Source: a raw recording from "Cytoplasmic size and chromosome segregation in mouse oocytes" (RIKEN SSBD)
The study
The authors artificially halve or double the cytoplasm of mouse oocytes, film controls alongside, and examine the spindle, which forms without centrosomes, and the chromosomes during meiosis I.

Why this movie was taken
It is one recording of many, made to compare oocytes of different cytoplasmic size. Whether this oocyte was halved, doubled or a control was not recorded, nor was the stage at the first frame. Left panel: confocal fluorescence, a maximum projection of 11 planes 4 µm apart. No markers are named; green (EGFP channel) is probably spindle microtubules and magenta (mCherry channel) probably chromosomes, both inferred. Right panel: transmitted light, middle plane only. Each field is 53 µm wide (0.119 µm per pixel), so it may not hold the whole cell. 200 frames, about 5.04 min apart, 0 to 1003 min; 20 are missing and black. Whole-field jumps are probably the microscope re-centring. Images are smoothed (gamma 0.8), with fixed contrast per channel, so a weak channel can show mostly background; bleaching is uncorrected.

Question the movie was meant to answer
How do the spindle and chromosomes behave over time in meiosis I, and does this depend on cytoplasmic size?

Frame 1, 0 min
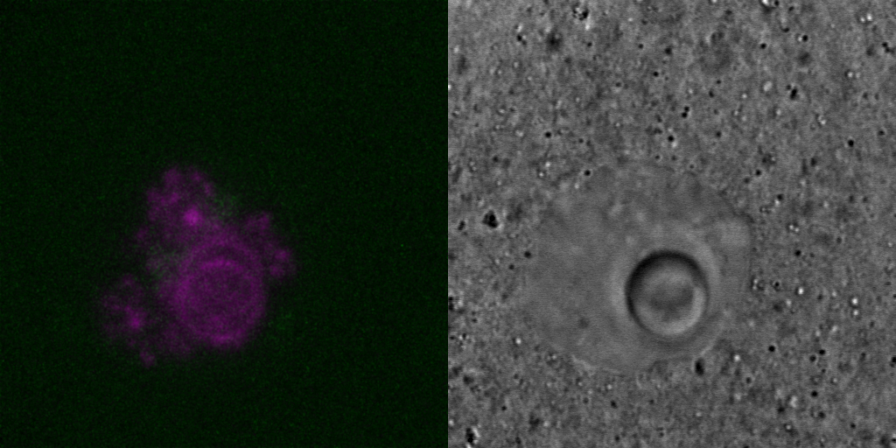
This mouse oocyte is still in prophase I arrest, or only just leaving it, because its large nucleus, the germinal vesicle, is intact. In transmitted light the nucleus is a smooth, granule-free area about 26 µm across with a clear border against the granular cytoplasm, and one dense nucleolus about 10 µm wide is in focus; another could lie above or below it. The probable chromosome signal wraps the nucleolus as a ring and extends into clumps with brighter foci, probably pericentromeric heterochromatin. Chromatin surrounding the nucleolus is known from other work to mark transcriptionally quiet oocytes ready to resume meiosis. The probable microtubule signal is close to background and no spindle is present.

In mouse oocytes, rising CDK1–cyclin B activity normally breaks down the nuclear envelope and condenses the paired homologous chromosomes. With no centrosomes, many microtubule-organising centres and chromatin-driven nucleation build a ball of microtubules that becomes bipolar. The spindle aligns the bivalents, moves toward the cortex, and separates homologues into a large oocyte and a small polar body.

The experiment asks whether cytoplasmic volume alters this sequence, perhaps through spindle assembly or by diluting factors released from the nucleus, including those behind the checkpoint that delays anaphase. This oocyte's size class was not recorded and its edge is not in view. Cytoplasm does fill the square field to all four corners, so if the cell is roughly round this section is at least about 75 µm across. Normal mouse oocytes measure 70–80 µm (PMC4728387), and halving that volume would give about 56–64 µm, so a halved oocyte is unlikely; a control and a doubled one cannot be told apart.

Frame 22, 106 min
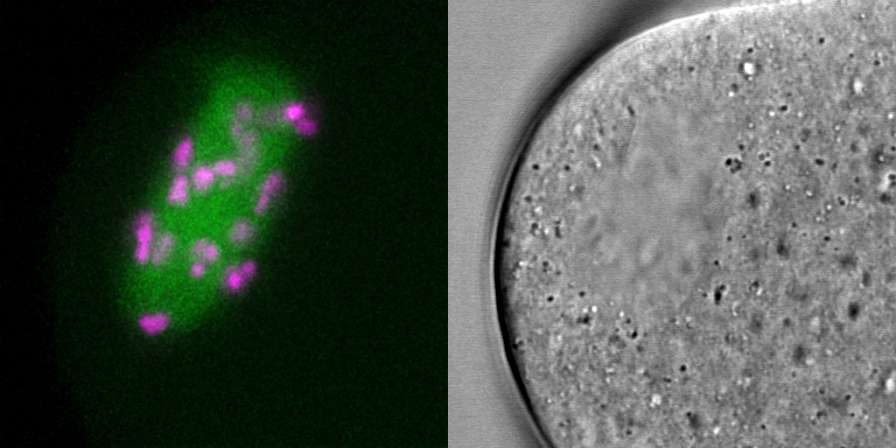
This oocyte has resumed meiosis and reached early prometaphase I: the nuclear envelope is gone, and a microtubule mass has formed around condensed, unaligned chromosomes. By 15 min the nucleus shows two chromatin-ringed nucleoli. By 35 min the chromatin has condensed into strands reaching out from shrinking nucleoli inside a still-intact nucleus. At 40 min the nuclear border and both nucleoli are gone, leaving only a smaller smooth patch, and the chromosomes have begun to gather into a tangle with little microtubule signal. That fits rising CDK1 activity dissolving the envelope and nucleoli, within one 5 min step here.

Between about 50 and 76 min the probable microtubule signal rises sharply, probably through chromatin-driven nucleation and microtubule-organising centres, though rising reporter expression could contribute. The mass then lengthens steadily from about 22 µm at 76 min to 35 µm at 106 min without widening, with separate, probably bivalent, chromosomes spread along it and out to both ends. Elongation has therefore preceded alignment, but focused poles are not resolved. The mass lies off-centre, about 8 µm from the oocyte edge and roughly parallel to it; this does not yet establish migration.

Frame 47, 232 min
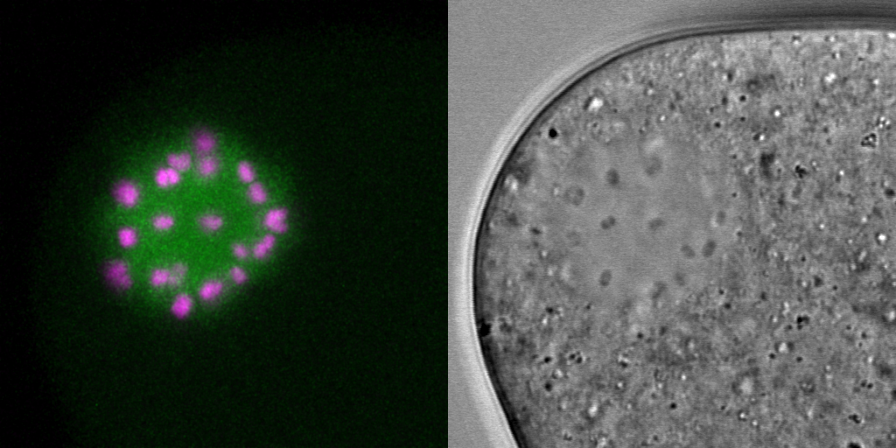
The chromosomes are still in prometaphase I but have spread into a more orderly ring, probably as the spindle changes shape or turns toward the viewer. Between about 126 and 171 min the elongated microtubule mass became rounder, and it is now about 22 µm across. By 232 min most of the compact chromosomes circle its edge, with two inside. I can separate about 19 bodies, close to the 20 bivalents expected in mouse.

Several chromosomes, including the inner two, are in focus together in the single transmitted-light plane. This favours a belt or early plate seen end-on, with the spindle axis tilted along the line of sight, although true shortening could also contribute. In other mouse oocytes, chromosomes form such a belt around the rim of the future spindle equator before they are stretched and bioriented (PMC12457643). Two outlying chromosomes at 212 min suggest that congression is still incomplete.

The earlier elongation therefore need not mark a stable bipolar spindle. The mass remains roughly 7 µm from the oocyte edge, so migration is not evident, and homologues have not separated.

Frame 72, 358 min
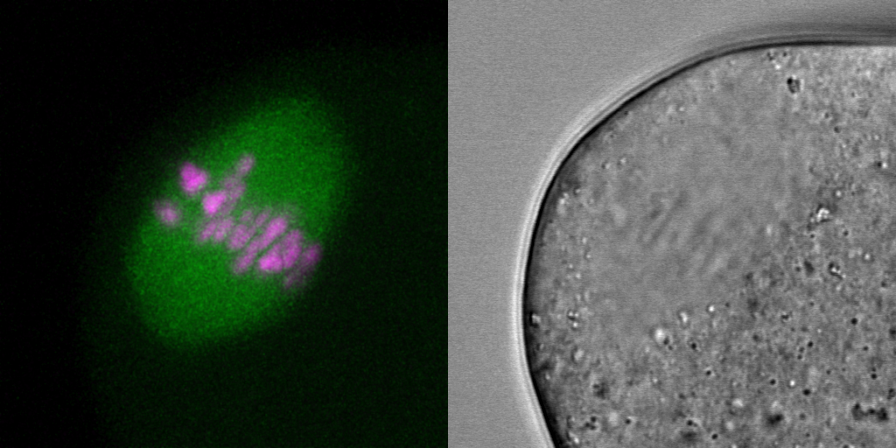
The oocyte has organised a bipolar-looking spindle and is drawing its bivalents toward a metaphase I plate, though alignment is unfinished. Between 257 and 302 min the probable microtubule mass lengthened from about 26 to 35 µm at nearly constant width, while the chromosome ring became a band across its middle, supporting the earlier end-on reading. Part of this change is therefore probably the spindle turning into the image plane, so its true elongation is uncertain.

From 252 min many bivalents appear stretched along the spindle axis, suggesting that kinetochore microtubules are pulling homologues toward opposite poles while chiasmata and cohesin hold them together. Between 318 and 358 min the band tightened, but several bodies on its cortex-facing side remain scattered. They may lack stable biorientation, which could help keep the checkpoint active.

The spindle remains barrel-shaped with broad ends, so its poles seem poorly focused. It lies roughly parallel to the cortex and about 5 µm beneath it, slightly nearer than before but without clear pole-first migration, and homologues have not separated.

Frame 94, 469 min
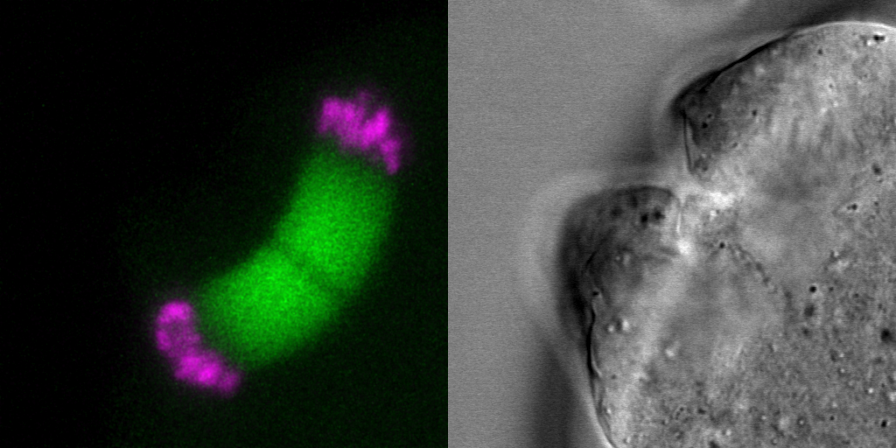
This oocyte has entered anaphase I and is starting cytokinesis. At 378–408 min the bivalents were still staggered over 9–12 µm along the spindle, although the spindle also looked shorter then, so tilt exaggerates this. From 413 min they drew into a band about 7 µm thick, with one bivalent still reaching toward a pole at 418–423 min and none clearly displaced at 433–444 min. Homologues had parted by 449 min, with groups about 10 µm apart and a few bodies trailing on the cortex-facing side. The sets then leapt to 24 µm apart by 454 min and 33 µm by 469 min, with no visible laggard. Probably APC/C activation had freed separase to cleave arm cohesin, as known in other oocytes.

The probable microtubules no longer extend beyond the chromosomes, suggesting poleward movement plus spindle elongation. They form a central spindle crossed by a dark midline from 454 min, probably antiparallel overlap excluding the reporter, which supports the microtubule inference.

The cortex bulges outward at two places by 454 min, one near each chromosome set, with the notch between them facing the midzone. By 469 min that notch is a deep one-sided cleft, probably through RhoA–actomyosin contraction, and the spindle bows inward. Paired bulges of this kind are described for anaphase II in other mouse oocytes, while most meiosis I spindles stand perpendicular to the cortex (PMC6168559). This one lay along the cortex, 3–5 µm beneath it, so it is being cut from the side; the daughters' sizes are unresolved.

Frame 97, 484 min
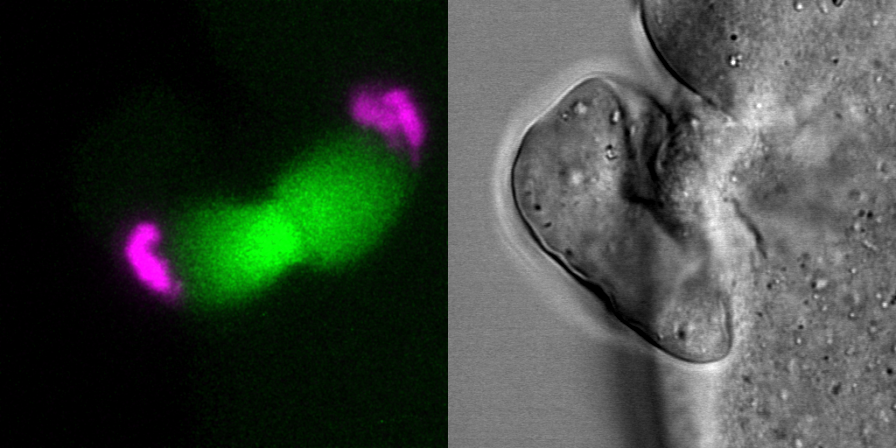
This oocyte is extruding one set of homologues into a forming polar body. The cortical cleft now closes on the midzone from both sides, so the ingression that was one-sided at 469 min has become two-sided. Of the two cortical bulges, the one over the outer set has grown into the lobe of the future polar body, while the other still stands on the oocyte side of the cleft. The probable microtubule waist narrows from about 12 to 9 µm, most sharply after 479 min, and brightens beside the constriction on the polar-body side. Probably the actomyosin ring is squeezing antiparallel microtubules into a denser bundle that will become the midbody; the dark overlap line fades as this happens.

The chromosome sets remain about 33–34 µm apart, so spindle elongation has largely stopped. Each has packed more tightly, especially the outer one. The spindle has straightened and its axis has swung by about 20° since 469 min, so that its outer end points into the lobe, though rotation of the whole cell could contribute.

The lobe is about 36 by 20 µm in this plane, but it is an irregular wedge, so its volume is not yet known. The midzone still bridges both sides, so abscission has not occurred.

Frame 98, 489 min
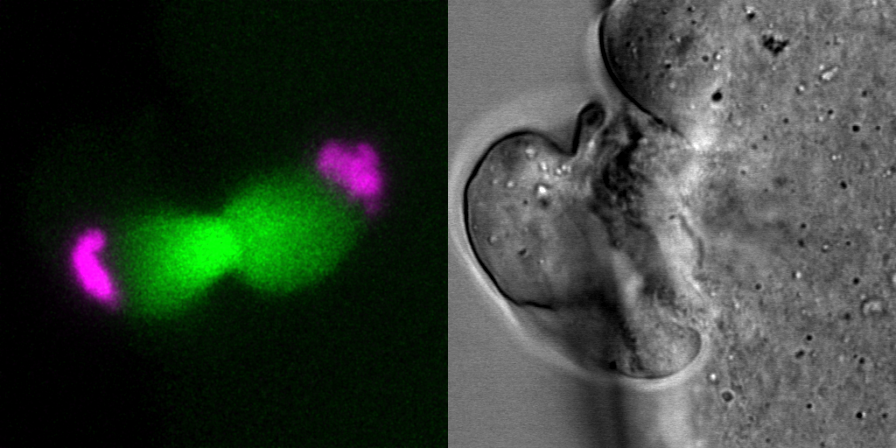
The furrow is still tightening around the midzone of this oocyte, and the polar body's own surface has become unsettled. The probable microtubule waist narrows by roughly 1 µm to about 7 µm, so the actomyosin ring has probably advanced slightly. The densest bundle remains on the polar-body side, and microtubules still join the two halves.

The chromosome sets stay about 33 µm apart, while their axis turns about 10°. The oocyte also shifts in the field, so this could be the cell turning as much as the spindle.

The lobe has changed from a smooth wedge to a notched, creased outline, with a finger-like bulge about 5 µm long next to the furrow. This probably reflects uneven cortical tension, with blebbing where the cortex is weak, although tilt through the single plane could contribute.

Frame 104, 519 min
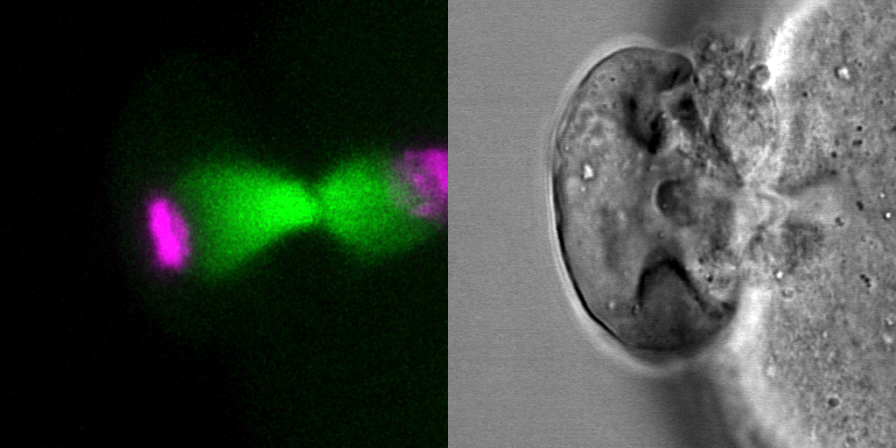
The oocyte's cytokinetic ring is compacting the central spindle toward a midbody. The probable microtubule waist narrows gradually from about 7 to 4 µm, and a thin dark line crosses it again from about 504 min. This is probably antiparallel overlap excluding the reporter, so its fading at 484 min need not have meant its loss. Microtubules flank the line on both sides, and abscission is not evident.

The chromosome sets stay about 32 µm apart, so constriction continues without further spindle elongation. The outer set is a compact bar. The oocyte's set looks looser and increasingly overlaps microtubule signal, possibly early reorganisation toward a meiosis II spindle, although projection of a tilted spindle could look the same.

The polar body dents, becomes angular and rounds up between frames, and its finger-like bulge is gone. The oocyte bulge beside it also relaxed by 494 min. Cortical tension is probably still fluctuating, with internal creases remaining at 519 min.

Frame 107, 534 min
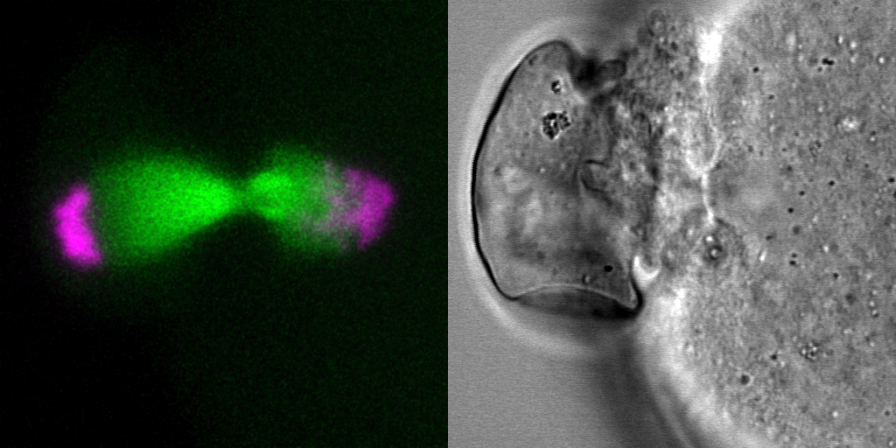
The oocyte is close to finishing its furrow, with the central spindle reduced to a slender, midbody-like bridge. The probable microtubule neck narrows only slightly, to about 3 µm, but its sharp dark line has become a longer dim stretch by 534 min. That could be compacted overlap excluding the reporter or some loss of microtubules there. Faint signal still spans the neck, so abscission is not evident. In transmitted light, a thin bright boundary now runs along the base of the polar body, probably ingressing oocyte membrane.

The two halves are diverging: the polar body keeps a broad microtubule fan, while the oocyte's half shrinks and resolves into two bundles that overlap its loose chromosomes. This modestly supports early meiosis II reorganisation, although projection remains possible. The outer set stays compact but bends. The sets are about 33 µm apart, within about 1 µm of their spacing at 514 min, so renewed elongation is not established.

The polar body keeps folding and changing outline, suggesting its cortical tension has not settled.

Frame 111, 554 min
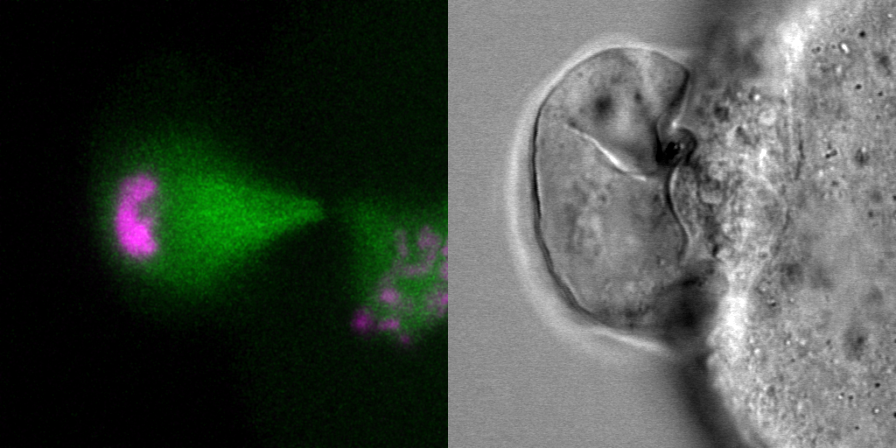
The oocyte is dismantling its half of the anaphase spindle and loosening its chromosomes, while the polar body keeps both its microtubule cone and a compact set. On the oocyte side, the probable microtubule bundle shrinks by 544 min, then fades to a weak haze by 549–554 min. The chromosomes loosen from a cap about 10 µm wide at 534 min into separate bodies, probably dyads, spread over about 15 µm by 549 min. No nucleus re-forms, consistent with CDK1 activity rising again toward meiosis II, as known in other oocytes; the polar body does not follow the same course in this interval.

The oocyte's set also swings out of line with the polar-body cone, suggesting weaker mechanical coupling. The probable microtubule gap at the neck widens to about 3–4 µm by 554 min, but a membrane bridge or dense midbody could persist, so abscission is unproven.

The two bundles I read at 534 min as possible meiosis II reorganisation now look more like anaphase remnants. The polar body folds deeply at 544 min, then rounds again, although creases remain.

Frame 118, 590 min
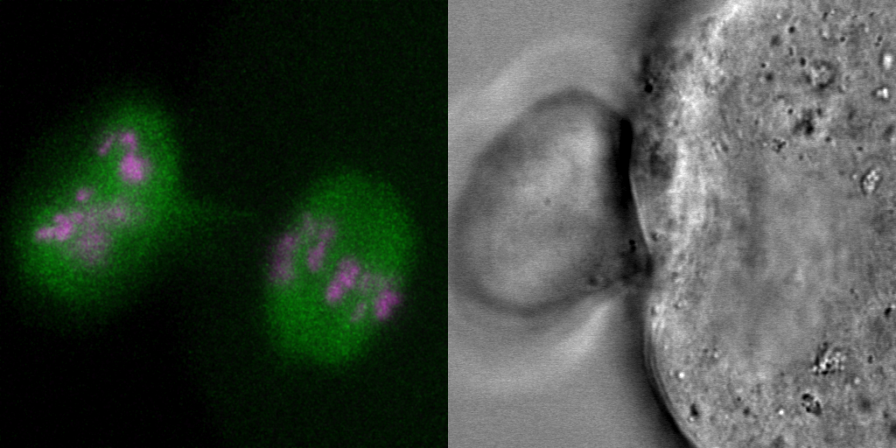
The oocyte has rapidly built what is probably its meiosis II spindle. The probable microtubule haze thickens from 559 min into a rounded mass by 575 min. By 590 min it is a broad-ended barrel about 23 by 17 µm, with the chromosomes banded across its middle and no outlier visible. Many are stretched along the spindle axis, suggesting that sister kinetochores are being pulled apart while protected centromeric cohesin holds the dyads together. Assembly took tens of minutes, against hours in meiosis I. The spindle lies roughly parallel to the cortex, 7–9 µm away.

The polar body followed later, so my 554 min contrast was one of timing. Its compact chromosome set opens by 575 min and scatters into clumps by 590 min as the microtubule cone collapses. Signal now fills almost the whole polar body, so dispersed reporter cannot be told from disordered microtubules. It looks rounder, about 27 by 21 µm, though out of focus. A faint strand still points toward the neck, leaving abscission unproven.

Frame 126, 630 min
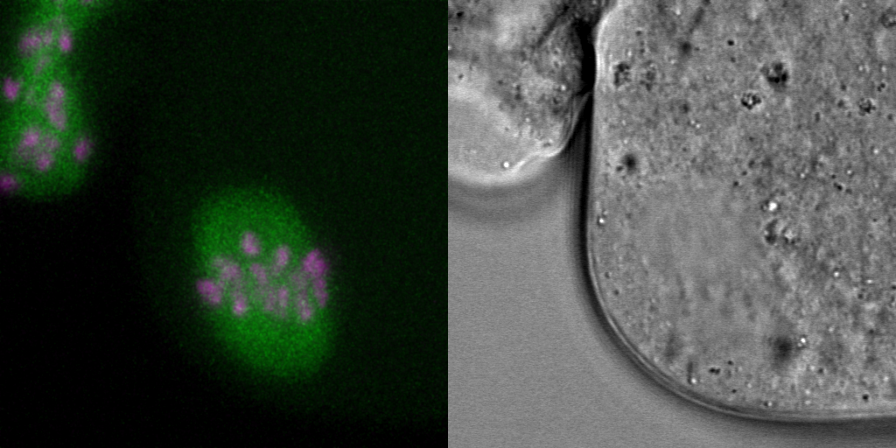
The oocyte is holding a probable metaphase II spindle while its polar body, later, assembles one of its own. The oocyte's spindle stays about 24 by 16 µm, and its dyads form a band that opens into an oval ring by 625 min and narrows again by 630 min, more likely the spindle tilting than alignment being lost. No sister chromatids separate; eggs are known to arrest here because Emi2 restrains APC/C.

In the polar body, the clumps at 605–610 min have become many separate bodies by 625 min, strung along a microtubule-rich band about 11 µm wide. That band is much narrower than the polar body, so my 590 min doubt about dispersed reporter now leans toward real microtubules, probably built under lingering CDK1 activity, though without clear poles or a plate.

The microtubule strand at the neck is gone by 605 min. Between 610 and 625 min the spindle's distance from the visible contact roughly doubles, to about 30 µm. The polar body may be rolling or the oocyte turning; abscission remains unproven.

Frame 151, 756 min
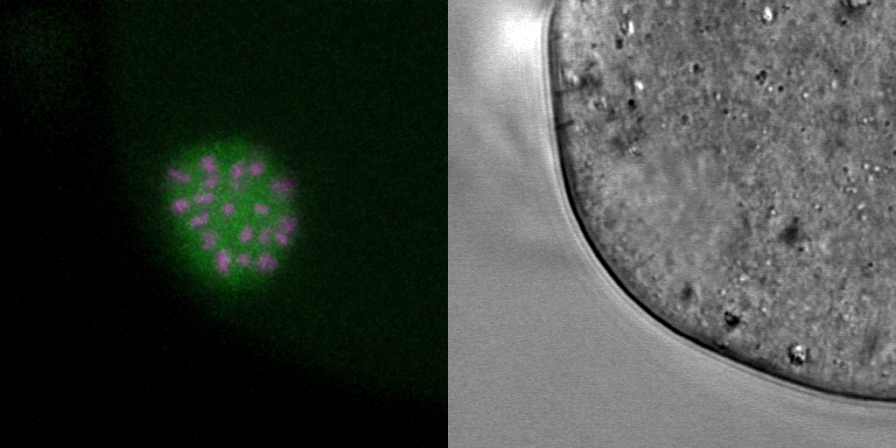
The oocyte is holding a metaphase II arrest, and it now shows the plate face-on because the spindle has gradually turned its axis toward the viewer. The barrel is still about 24 µm long at 696 min, while the dyads spread from a band into a broader disc. By 736–756 min the probable microtubules form a round mass about 16–18 µm across, close to the barrel's earlier width. This strengthens the tilt reading at 630 min over true shortening or lost alignment.

I can separate about 19–20 chromosome bodies, matching the 20 dyads expected after balanced homologue segregation, although overlap prevents a firm count. Separated sister sets should give nearly twice as many, so anaphase II is unlikely, consistent with Emi2-maintained arrest.

The spindle stays near the cortex. The polar body loses focus by 650 min and then largely leaves the field, so whole-oocyte rolling probably contributes to the turn. Its own spindle-like mass had become rounder by 650 min, but its fate and abscission cannot be followed.

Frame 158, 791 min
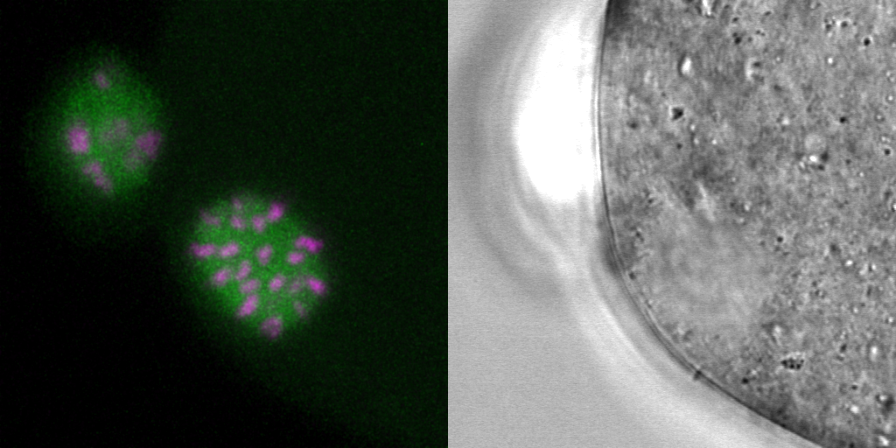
The oocyte is holding its metaphase II arrest, while its polar body remains condensed without forming a proper plate. Viewed face-on, the oocyte's probable microtubule mass stays about 16–17 µm across and about 3 µm from the cortex. About 19–20 dyads keep much the same arrangement from 766 min, so the plate is stable, with no sign of sister separation.

The polar body re-enters the imaged depth from about 766 min, probably as it or the oocyte rolls, so its fate can be followed again. Its chromosomes lie in a few clumps, mostly around the edge of a rounded microtubule-rich mass about 14 by 18 µm, with no resolved poles. It has therefore neither re-formed a visible nucleus nor divided, probably because its spindle attaches or positions chromosomes poorly; clumping or degeneration could also contribute.

The oocyte's edge runs smoothly beneath the polar body, and no microtubule bridge is visible. That suits abscission, but a thin bridge out of plane remains possible.

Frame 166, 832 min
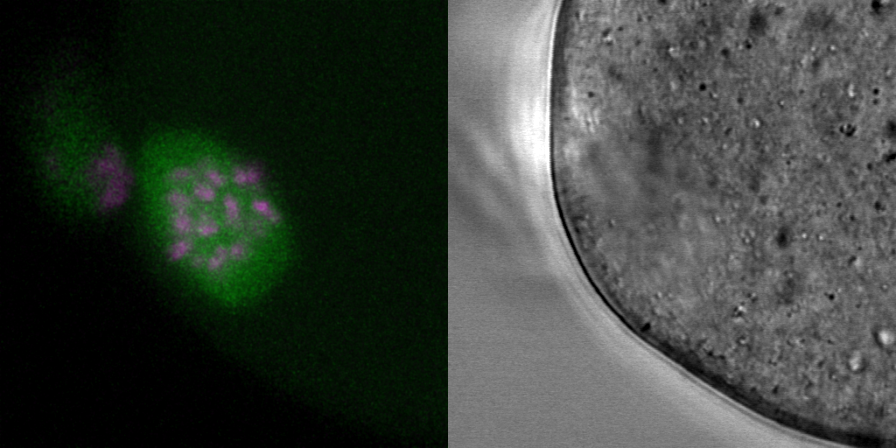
The oocyte is still holding its metaphase II arrest, while its spindle swings partway back toward a side view. Through 817 min the probable microtubules stay rounded around a face-on plate. By 832 min they form an oval about 23 by 15 µm, with chromosome-free microtubules beyond both sides of a broad chromosome group. That length matches the barrel at 696 min, so the intervening roundness was mostly tilt, not true shortening. The dyads overlap more but remain one group, with no sign of anaphase II. The spindle again lies close and roughly parallel to the cortex.

The polar body blurs and fades by 827–832 min as the spindle turns, so whole-cell rolling probably contributes, though refocusing could also dim it. While better placed at 806–817 min, it showed roughly ten separable chromosome bodies, so my "few clumps" at 791 min partly reflected overlap and viewing angle. They remain condensed and spread, without a clear plate; its later fading is not evidence of degeneration.

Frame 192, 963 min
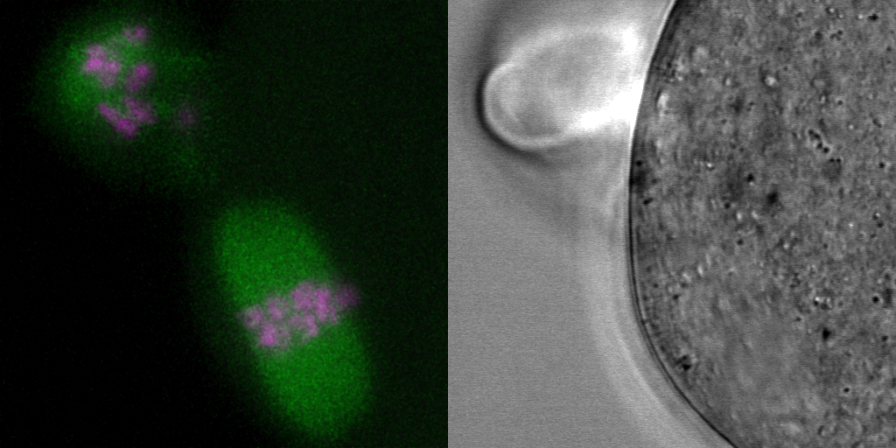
The oocyte is still arrested at metaphase II, and its spindle has turned side-on enough to reveal a true bipolar barrel. Between 867 and 887 min the dyads collapse from a broad group into a plate about 4 µm thick across the middle, with probable microtubules on both sides; the plate stays that narrow to 953 min. It broadens slightly by 963 min, probably from renewed tilt, with no separating sets, consistent with Emi2 restraining APC/C some 370 min after the spindle formed.

The barrel measures about 29–30 by 14–15 µm from 882 min, so the 24 µm I treated as matching its true length was probably foreshortened, though slow growth is possible. It lies roughly parallel to the cortex and only about 3 µm beneath it, closer than when it formed.

The polar body rolls back into view, with its rim sharp by 963 min. Its chromosomes remain condensed in scattered clumps amid diffuse microtubule signal, with no clear plate or nucleus. The oocyte's unbroken edge beneath it, without a visible bridge, still favours abscission.

